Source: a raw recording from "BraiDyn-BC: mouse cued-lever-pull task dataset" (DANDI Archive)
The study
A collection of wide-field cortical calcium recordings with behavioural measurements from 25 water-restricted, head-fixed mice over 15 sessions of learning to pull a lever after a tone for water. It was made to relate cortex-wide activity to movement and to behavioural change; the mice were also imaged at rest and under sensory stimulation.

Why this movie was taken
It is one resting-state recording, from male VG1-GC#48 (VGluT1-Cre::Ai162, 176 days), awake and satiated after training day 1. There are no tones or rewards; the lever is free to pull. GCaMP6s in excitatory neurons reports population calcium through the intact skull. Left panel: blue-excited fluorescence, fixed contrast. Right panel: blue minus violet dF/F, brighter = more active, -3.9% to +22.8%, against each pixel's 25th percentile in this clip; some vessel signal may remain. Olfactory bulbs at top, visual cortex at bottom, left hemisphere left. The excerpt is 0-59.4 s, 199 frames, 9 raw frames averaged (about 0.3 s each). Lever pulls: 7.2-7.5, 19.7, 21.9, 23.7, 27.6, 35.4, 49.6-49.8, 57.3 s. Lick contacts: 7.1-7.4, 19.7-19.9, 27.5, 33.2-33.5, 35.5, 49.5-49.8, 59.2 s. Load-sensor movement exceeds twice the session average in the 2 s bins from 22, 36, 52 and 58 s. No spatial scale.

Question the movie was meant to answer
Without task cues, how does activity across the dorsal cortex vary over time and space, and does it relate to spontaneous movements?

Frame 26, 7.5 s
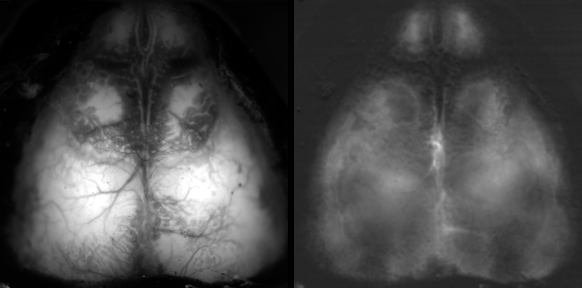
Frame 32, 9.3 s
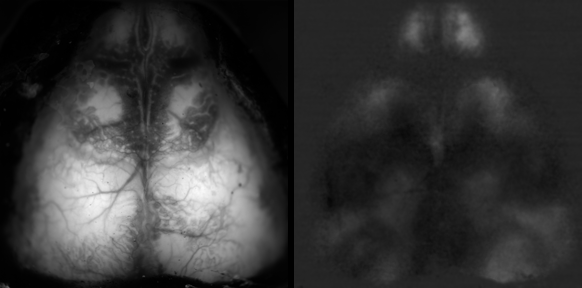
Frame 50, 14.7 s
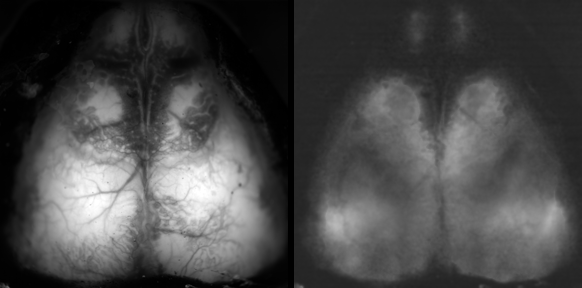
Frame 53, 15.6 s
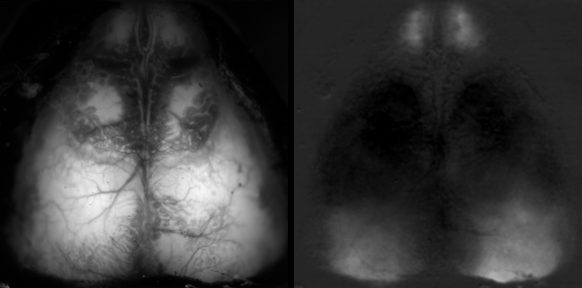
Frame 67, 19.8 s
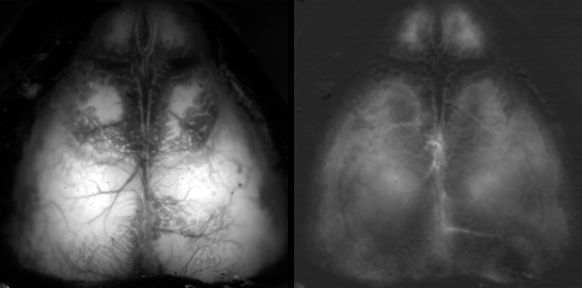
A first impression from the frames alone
Two kinds of spontaneous pull: frontal-lateral with licking, visual-posterior without. Seen: pulls paired with licks at 19.7, 27.6 and 35.4 s come with frontal-lateral activity and low visual cortex, and at 7.2 s visual cortex lags. Pulls without licks at 21.9 and 57.3 s come with visual-posterior activity and weak frontal activity; 23.7 s falls inside ongoing somatosensory activity. The lick-free pulls lie in or just before bins of strong load-sensor movement (22 and 58 s). Inference: the first kind may be leftover pull-then-lick action from training, the second incidental lever displacement during body movement. This would explain why no single cortical order precedes pulls. The 49.6 s pull is a partial exception, since it has licks but right visual cortex is already active. Anterolateral motor cortex is known to be involved in licking.

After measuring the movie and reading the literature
Resting pulls: cortical map follows licking or movement
In one minute of rest, lever pulls with a lick mostly came with a different cortical picture from pulls without one, but the same pictures also appeared once at a lick and once at a body movement with no pull, and the split was not found in the same mouse two days later.

Two things cannot be settled here: whether the pulls were deliberate, since the movies carry no lever trajectory or video, and whether the split survives many pulls. What follows concerns eight pulls in one minute of one mouse.

The contrast itself is real in this clip. Seven of eight pulls resemble their own class more than the other when each is left out; the lick-paired pull at 49.6 s does not. At the pull, visual cortex averages 1.4% with licks and 11.7% without, and frontal-minus-visual contrast exceeds every circular shift of the event train. The frontal half is weaker: anterolateral frontal activity alone is not significant and lateral cortex does not differ. At 57.3 s the visual rise mostly follows the pull. The load sensor does not separate the classes. Two of the three lick-free pulls belong to one bout.

I read the maps as signs of accompanying action and ongoing state rather than kinds of pull. A lick without a pull at 33.2 s has the lick map, and a movement bout without a pull at 52.5 s has the lick-free map, each above 98% of frames far from pulls. But the other lick without a pull, at 59.2 s, lacks the lick map, although it falls inside a bout. Lick-like maps also occur with neither lick nor pull at 39.9 and 45.6 s, so they do not mark licking specifically. And a bout map at lick-free pulls is also what accidental displacement during body movement would give, so that half of the reader's idea is not excluded.

Other movies give a mixed answer. In the same mouse on training day 3, six lick pulls and seven lick-free pulls do not separate, and the contrast leans the opposite way (-0.74, interval -1.86 to 0.40, against +3.34 here). Mouse #109 shows no split with two against two. Mouse #63 shows one on the whole-map test (p 0.008), resting on two lick pulls. Day 3 is a task session, so it is not a clean replicate.

A midline-vessel flash, probably vascular or mechanical, accompanies all five lick pulls and none of the lick-free ones, but does not follow licking on day 3.

The passages read in the source paper count resting pulls without mapping them. Both pictures are known from resting and locomoting mice without a lever (PMC10592480), and lick-biased anterolateral motor responses are known (PMC10255067). What is left is a small, unreplicated sorting of pulls.

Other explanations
1. The reader's two kinds of pull, leftover pull-then-lick v incidental displacement: about 20%. For: 7 of 8 pulls sort by lick; bout map at 52.5 s resembles the lick-free pulls, which fits incidental displacement DURING a bout; vessel flash pattern; hint in mouse #63. Against: lick map at a lick without a pull (33.2 s), no split on day 3, where lick-free pulls 9.9 and 17.9 s are the most frontal-bright. Lick and pull times are listed to 0.1 s and differ by about that, so their order is not resolved.

2. Chance sorting of strong ongoing fluctuations: about 18%. For: ALM reaches 21% at 39.9 s and 15% at 45.6 s with no pull or lick; classes defined after looking; 21.9 and 23.7 s lie in one bout. Against: shift test.

3. Vessel, motion or correction artefact: about 5%. For: sinus flash at licks in a blue-minus-violet picture. Against: change is bilateral and parcel-shaped away from the sinus; shift at most 0.04 px.

4. Pull length rather than licking: about 2%. Spearman rho 0.02, 0.39, -0.63, 0.36 in four movies, none significant.

Processing: nine-frame averaging (0.3 s) cannot create opposite visual and frontal levels, and the contrast spans frames -1 to +2, but it hides lick-pull order. The per-clip 25th-percentile baseline and floor clipping may flatten low visual values. The choice of a one-minute excerpt could have produced the apparent class split by chance; this is the main risk.

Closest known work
Nearest: PMC10592480 (opened in part), wide-field imaging of resting mice: strong anterolateral frontal fluctuations at rest, decoupled from posterior cortex; hindpaw and visual activation with little net frontal activation at locomotion onset. Same: both pictures seen here, without any lever. Differs: wheel, no lever or lick.

PMC10255067 (opened in part): ALM recordings during spontaneous licking and unrewarded forelimb retraction; more neurons respond to licking. Differs: single units, one area, no lick-paired pulls.

PMC9671502 (opened in part): wide-field imaging before self-initiated pulls, licks and paw movements decoded, earlier pulls excluded by lockout. Differs: rewarded pulls, no two-map split in the passages read.

PMC7332290 (opened in part): ALM linked to licking and hindlimb cortex to body movement. Differs: cued licking, no lever.

Left as new: only the sorting of 8 unrewarded resting pulls in one clip by lick pairing.

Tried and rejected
Rigid motion: at most 0.04 px. Load-sensor class difference: none. Pre-pull ALM as predictor: none. Pull duration (suggested by mouse #63): not significant. Midline flash as lick marker: in this clip only, not day 3. My first statement that the split appears in no other movie was too strong: the whole-map test in mouse #63 gives p 0.008 with 2 lick pulls. Literature searches found no resting-pull split by licking and no lick-locked sinus flash.

